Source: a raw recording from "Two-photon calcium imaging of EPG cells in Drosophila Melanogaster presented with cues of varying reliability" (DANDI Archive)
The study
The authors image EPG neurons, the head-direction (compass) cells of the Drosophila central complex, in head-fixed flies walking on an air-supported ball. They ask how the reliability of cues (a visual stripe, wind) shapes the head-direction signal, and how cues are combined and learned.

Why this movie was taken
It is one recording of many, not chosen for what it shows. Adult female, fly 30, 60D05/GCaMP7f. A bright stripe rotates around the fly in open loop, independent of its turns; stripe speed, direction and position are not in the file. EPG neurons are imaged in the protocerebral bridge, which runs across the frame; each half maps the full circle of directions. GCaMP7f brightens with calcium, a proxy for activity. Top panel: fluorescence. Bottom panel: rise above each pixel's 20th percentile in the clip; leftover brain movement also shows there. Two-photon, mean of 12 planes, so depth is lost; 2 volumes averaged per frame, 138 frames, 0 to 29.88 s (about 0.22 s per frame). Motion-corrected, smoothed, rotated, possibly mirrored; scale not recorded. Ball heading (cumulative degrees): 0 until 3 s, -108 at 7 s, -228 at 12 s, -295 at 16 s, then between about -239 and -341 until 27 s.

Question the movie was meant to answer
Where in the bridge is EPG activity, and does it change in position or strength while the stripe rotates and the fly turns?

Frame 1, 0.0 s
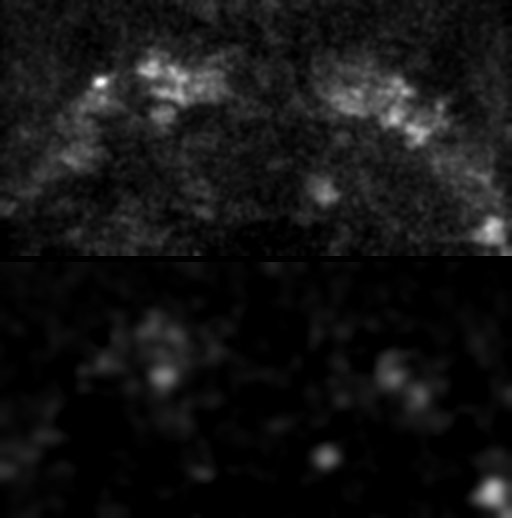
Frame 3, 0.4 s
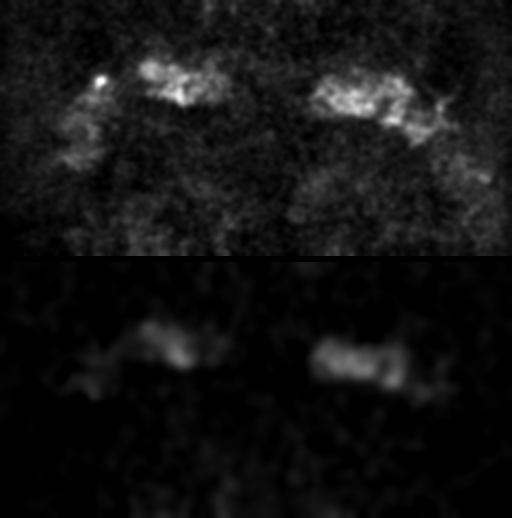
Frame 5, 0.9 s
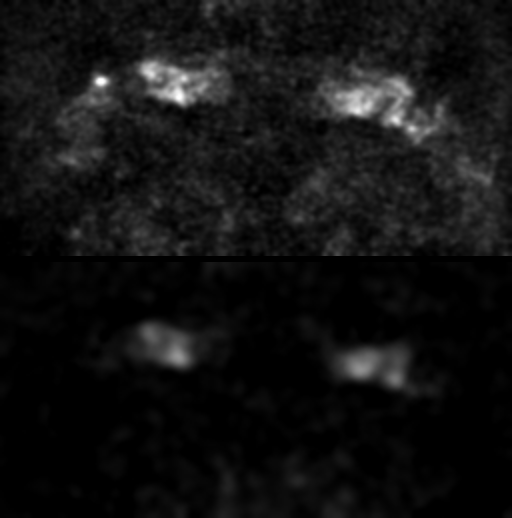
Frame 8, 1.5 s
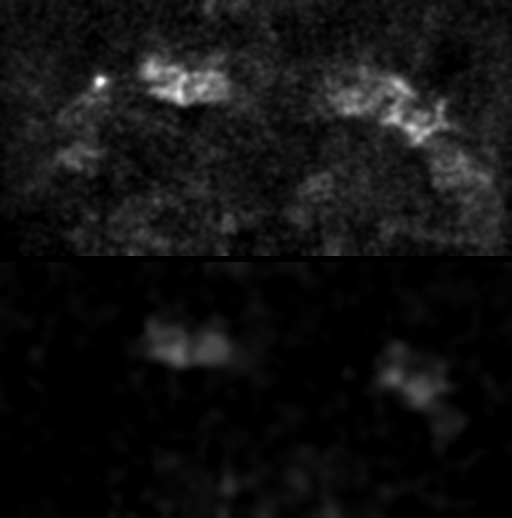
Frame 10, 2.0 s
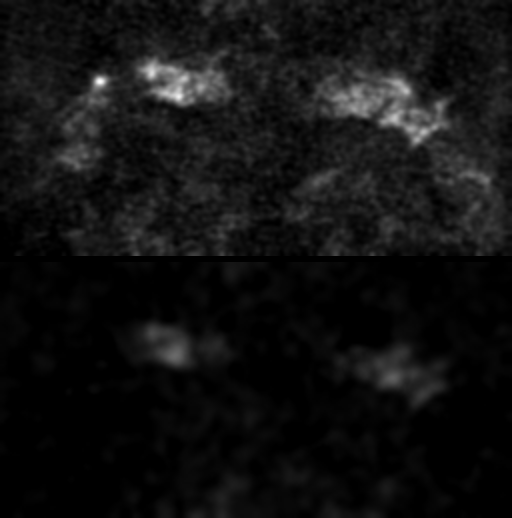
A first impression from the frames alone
Same rhythm, two modes: the EPG bump first swings part-way and back, then switches to full one-way laps. Seen: up to about 4.8 s, activity goes from medial to mid/outer-mid glomeruli and returns (0.4-1.5 s out, back by 2.4 s; out again by 3.3 s, back by 4.1 s), with lateral ends nearly dark. At 5.0 s it runs on to the lateral end, and by 5.9 s the bump has wrapped. The outer reach at 1.5 and 3.3 s is about equal, so the swing does not grow gradually before it breaks out. The medial site pulses about every 1.9 s in both modes. Inference: a rotating input competes with a fixed one (a sticky attractor position, a static cue such as wind or arena light, or an uneven visual map). If the fixed vector is larger, the sum swings; once the rotating one is larger, it circles. The switch would then be a threshold in relative cue weight, which is what the study is about.

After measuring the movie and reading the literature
Fly compass first rocks, then circles
In one fly shown a circling stripe, the compass signal rocked back and forth twice and then went round and round on nearly the same beat; a second fly also switched between rocking and circling, but what causes the switch was not tested.

What is not shown comes first. The stripe's position is not logged, contrast was not varied, and this fly shows one transition, so cause and threshold are untested. The movement explanation fails in the other fly that could test it.

Compass (EPG) neurons hold a bump of activity that visual cues can pull. Here the bump moves out by about 60-70 degrees and back twice, to nearly the same turning point, in both bridge halves. A third sweep, starting at 4.1 s, does not return, and from 5.9 s the bump laps every 1.896 s. The observation is confirmed.

The beat is carried across the switch: early pulses lead the extrapolated lap clock by 0.08-0.19 s. One vector fit gives equal phases, 50 and 49-50 degrees, but position-by-position comparison gives an 11-21 degree offset. Direction is weak in the swing: the forward component barely exceeds the backward one in the second cycle (0.045 vs 0.038). The pixels therefore show a shared rhythm, and the unbroken rotation of the drive is inferred, helped by Methods that describe constant speed. Across the switch the forward component grows 3.4-fold and the fixed one shrinks.

Fly 64 also switches, from laps to about three swings and back, turning throughout. Its fixed part exceeds the rotating part in those swings and not in the laps before. Yet its decoded phase also stalls while still at about 7.5-13.5 s with a ratio above one, so the two-part description does not cover everything. It also laps at about 3-7.5 s while still. Switching is thus clear in 2 of 4 open-loop movies, 2 of 3 flies; fly 62 is undecidable and fly 30's slow movie shows none.

I favour competition between a held direction and a rotating drive (65%). Movement as trigger here is 40%: one of one transition in fly 30, none of two in fly 64.

Could the processing have made it? Averaging 12 planes and two volumes loses depth and blurs fast motion, so two bumps could look like one that swings; the clip holds only 30 s. A background dip of about 20% overlaps the transition (3.5-6.1 s), but follows two swings, and background is equal in the early swing and most laps. Projection would not make the bump return twice in both halves.

Nearest opened paper: PMC9729112, linking turning speed to bump strength and dopamine to cue influence. A model alternates between cue and shifting input (PMC11365315). The source's Extended Data Fig. 7 uses this stimulus but could not be seen. Left as new is the rock-to-lap switch itself.

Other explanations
1) Stripe (or arena pattern) oscillated before 5 s on the same beat. Not excluded by pixels; Methods list only constant-speed rotation. 8%.
2) Focus change. For: background dip at 3.5-6.1 s overlaps the transition. Against: two swings precede it and the background is equal before and in most of the laps. 5%.
3) Self-motion drives the laps. Against: about 25 deg/s mean turning over 5-16 s vs about 190 deg/s bump; net only +56 deg over 16-27 s while laps continue. A push at breakout remains possible. 7%.
4) Uneven visual map or limited effective field, bump relaxing between passes: same two-vector form, not separable. 20%, overlapping the main account.
5) Two bumps, one standing and one faint travelling, blended by slow GCaMP and averaging. Fly 64 at 4-14 s shows a standing patch with faint travelling activity. 25%, a variant.
6) Time since start or plasticity, rather than movement, tipped it. One transition; not separable. 30%.

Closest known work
PMC9729112 (opened, passages): nearest known. Bump amplitude and ExR2 dopamine rise with rotational speed; ExR2 activation increases the cue's influence on the bump; open-loop bar at about 18 deg/s. Same: movement-related strengthening of bump and, through dopamine, of cue influence. Differs: about ten times slower bar; no swing-to-lap switch in the passages read.
PMC11365315 (opened, passages): ring-attractor model; bump alternates between a fast cue and a shifting input. Same: competition causes failed tracking. Differs: simulation, moving rather than fixed competitor.
PMC12321575 (opened, passages): source; shifted cue followed or ignored according to weight. Differs: no switch under continuous rotation.
PMC3866453, PMC10060160: not opened (abstracts).
Left as new: rocking and lapping on nearly the same beat within one recording, in 2 flies.

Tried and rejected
Unwrapped lap slope (166 deg/s) spoiled by slips; pulse times used. Bootstrap of the phase fit is sign-degenerate, 41-236 deg, not used. Frame-permutation test (0 of 2000) ignores autocorrelation between frames, so it is too lenient and is not relied on. Speed correlates with the rotating part 0.55 and 0.58 in flies 30 and 64, but 0.19 in fly 62, and with the fixed part -0.51 and +0.56 (opposite signs); windows overlap; no weight given. Movement gate rejected as necessary or sufficient by fly 64. Fly 62's stripe period not settled. Not run: anatomical angle map, background-corrected vector fit, surrogate preserving autocorrelation. All ten searches used.

